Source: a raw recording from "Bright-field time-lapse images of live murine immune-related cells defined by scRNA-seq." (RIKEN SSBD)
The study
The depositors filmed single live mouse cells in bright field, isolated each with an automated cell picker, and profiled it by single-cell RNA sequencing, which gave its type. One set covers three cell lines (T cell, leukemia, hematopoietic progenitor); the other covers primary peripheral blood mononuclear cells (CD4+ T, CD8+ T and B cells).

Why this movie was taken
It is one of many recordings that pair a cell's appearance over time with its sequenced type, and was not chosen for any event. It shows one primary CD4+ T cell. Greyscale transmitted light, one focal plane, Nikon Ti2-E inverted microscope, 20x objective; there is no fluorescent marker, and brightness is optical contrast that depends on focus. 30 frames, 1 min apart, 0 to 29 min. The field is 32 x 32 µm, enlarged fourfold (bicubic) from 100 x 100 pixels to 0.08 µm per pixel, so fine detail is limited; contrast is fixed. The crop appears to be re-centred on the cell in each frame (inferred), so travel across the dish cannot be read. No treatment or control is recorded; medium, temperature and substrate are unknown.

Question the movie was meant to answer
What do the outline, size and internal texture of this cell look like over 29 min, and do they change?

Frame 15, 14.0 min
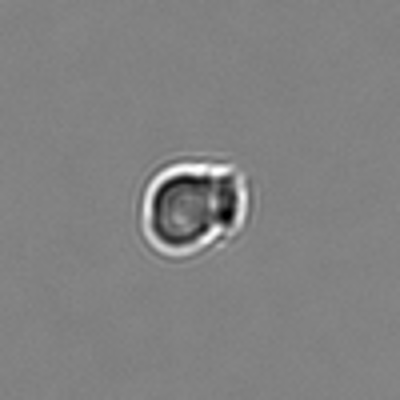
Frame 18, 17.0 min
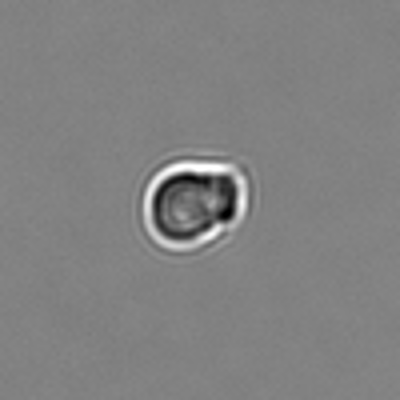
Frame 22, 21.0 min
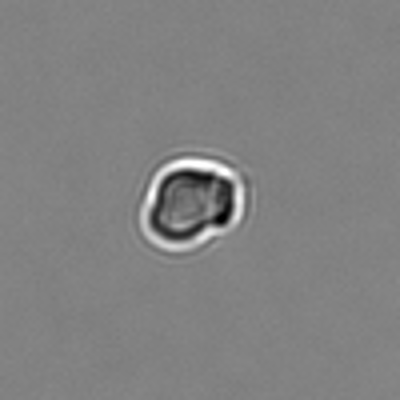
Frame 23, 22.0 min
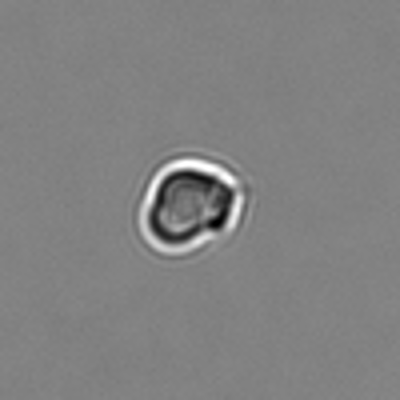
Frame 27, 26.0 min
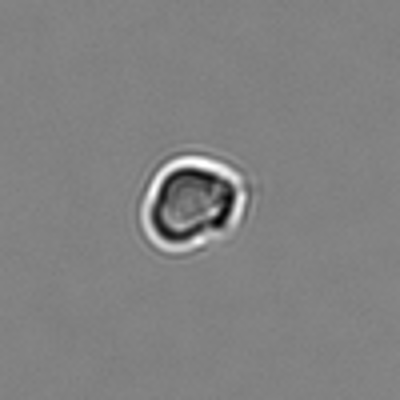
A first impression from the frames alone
One-minute switch of the main body into a second lasting form while the cap stays put. Seen: from 10 to 20 min the body keeps a smooth round far end, a roughly concentric inner contour and an eccentric pale spot toward the far end, on the side of the dark lobe. At 21 min the far flank is dented, an adjoining lobe bulges, the inner contour is angular and the pale spot is no longer recognisable at its former place. The cap and dark lobe barely move, and the new form largely lasts to about 27 min. Inference: a jump between two lasting states differs from the graded remodelling before it. The body may have rolled or snapped over relative to the cap, a patch of cortex may have contracted and locked, or the nucleus may have turned or deformed. A bump or small focus step is a plainer cause.

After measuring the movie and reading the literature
Sudden one-minute dent in a quieting T cell
In one film of one blood T cell whose shape had been settling down, the main body dented and changed within one minute while its side cap hardly moved, and the dent then mostly smoothed out, so the jump is real but its cause is unknown and a second stable state is not shown.

Lymphocytes change shape by contracting and relaxing the actin-myosin layer under the membrane, and loosely held cells can roll (established knowledge). This mouse CD4+ T cell remodelled strongly for ten minutes, forming a cap beside a rounder body, then grew quiet. Did the body then jump to a second lasting form? The evidence is one event in one cell.

First, what speaks against a lasting form. The flank dent appeared within one minute and mostly faded: about 0.14 um at 21 min and 0.03 um at 29 min at the inner edge, with the same fall under several edge settings. It is shallower still at the outer halo edge, and all depths are below one native pixel. Shallower dents of 0.10-0.12 um occurred earlier. Repeats or a return switch, which a two-state claim needs, are absent.

The jump itself is real. After in-plane shift and rotation, frame mismatch was about 4 grey levels, rose to 14.9 between 20 and 21 min, was 7.5 in the next minute, and then 2.5-3.5. It is the movie's largest only with rotation removed; three early intervals exceed it otherwise. The cap fitted as well as in the preceding minutes, while the body did not (residual 8.0 against 23.2). Whether the cap turned a minute later is uncertain, and the cap-body offset is no larger than at 18-19 min. The pale spot vanished and did not return, so part of the change did last.

Could the data handling produce it? Enlargement and re-centring move or smooth the whole image and would not change the body alone. Noise alters the dent by under 0.01 um. A focus step is unlikely: sharpness is unchanged, and a focus-like blip in plate5_60 alters its whole ring and returns. Projection matters more: a single plane can make a tilt look like a new shape.

I favour local body deformation at about 50%, against out-of-plane roll or twist at about 35%. Fading of the dent favours the first; lasting loss of the spot fits the second as well. Contraction, nuclear turning and snapping are untested.

None of five other movies shows a lasting isolated step, but only two could have revealed one.

The record mentions no such event and no source paper was found. The nearest paper opened reports spontaneous polarised shapes in cultured leukaemic lymphocytes (PMC7010256). What is left as new is the timing and place of one event. Fast z-stacks with nuclear and myosin markers would decide the cause.

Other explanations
(1) Body rolls or tilts out of the plane, or twists relative to the cap, about 35%. For: one-minute jump then stillness, lasting loss of the pale spot, 3% area change; the inner region alone prefers -27 deg, with a bad fit (11.7 of SD 16.2); a mirror image of frame 21 fits frame 24 slightly better than an unmirrored one (32.6 against 35.7, both poor). Against: the off-axis dark lobe stays put at 21->22, which disfavours whole-cell roll; a rigid roll does not predict a fading dent, though a slow roll back could. The deciding test, a z-stack, cannot be run. (2) Bump or flow moving a passive cell, about 8%; overlaps with 1. Not testable: re-centred crop, no neighbour, no stage log. (3) Focus step, about 3%. Against: sharpness and noise unchanged, halo peak and width change little and differ by side; the focus-like blip in plate5_60 frame 10 alters the whole ring and returns fully. (4) Splice or crop error, about 2%: noise and cap appearance are continuous. (5) Nuclear rotation alone, about 2%: the outline changes too.

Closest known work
Nearest: PMC7010256 (opened in passages): 10-38% of cultured human CLL cells spontaneously take comma-like polarised shapes, filmed every 110 s. Same: spontaneous lymphocyte shape change without added stimulus. Different: leukaemic human B cells; no one-minute body change beside a still cap in the passages read. Left as new: only the timing and place of this one event. Others, all opened in passages: PMC2808253, CCRF-CEM T cells, ROCK-dependent blebbing and unstable uropods after nocodazole; drug-treated. PMC7028084, blebbing in Arp3-knockdown primary T cells; knockdown and migration. PMC4328143, contractility fluctuations switch zebrafish progenitors to a stable-bleb form; a real state switch, other cell, myosin imaged. PMC9563996, 48 spontaneous mode switches in mutant Dictyostelium; repeated and reversible, other organism.

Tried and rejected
Whole-cell shift and rotation: does not fit. Mirror match as a crude flip test: 34.0 mirrored against 26.7 unmirrored for frame 22, 32.6 against 35.7 for frame 24; all poor, undecided. Return to an earlier form (frames 4, 5, 7, 9 onto 24): 37.5-41.0, no match. First outline tracer mis-tracked the cap in frames 25-28, so its state distances are not used; body-half dent re-measured. Claim of a delayed cap turn: weakened by a check. Claim that early dents were equal: corrected to shallower.

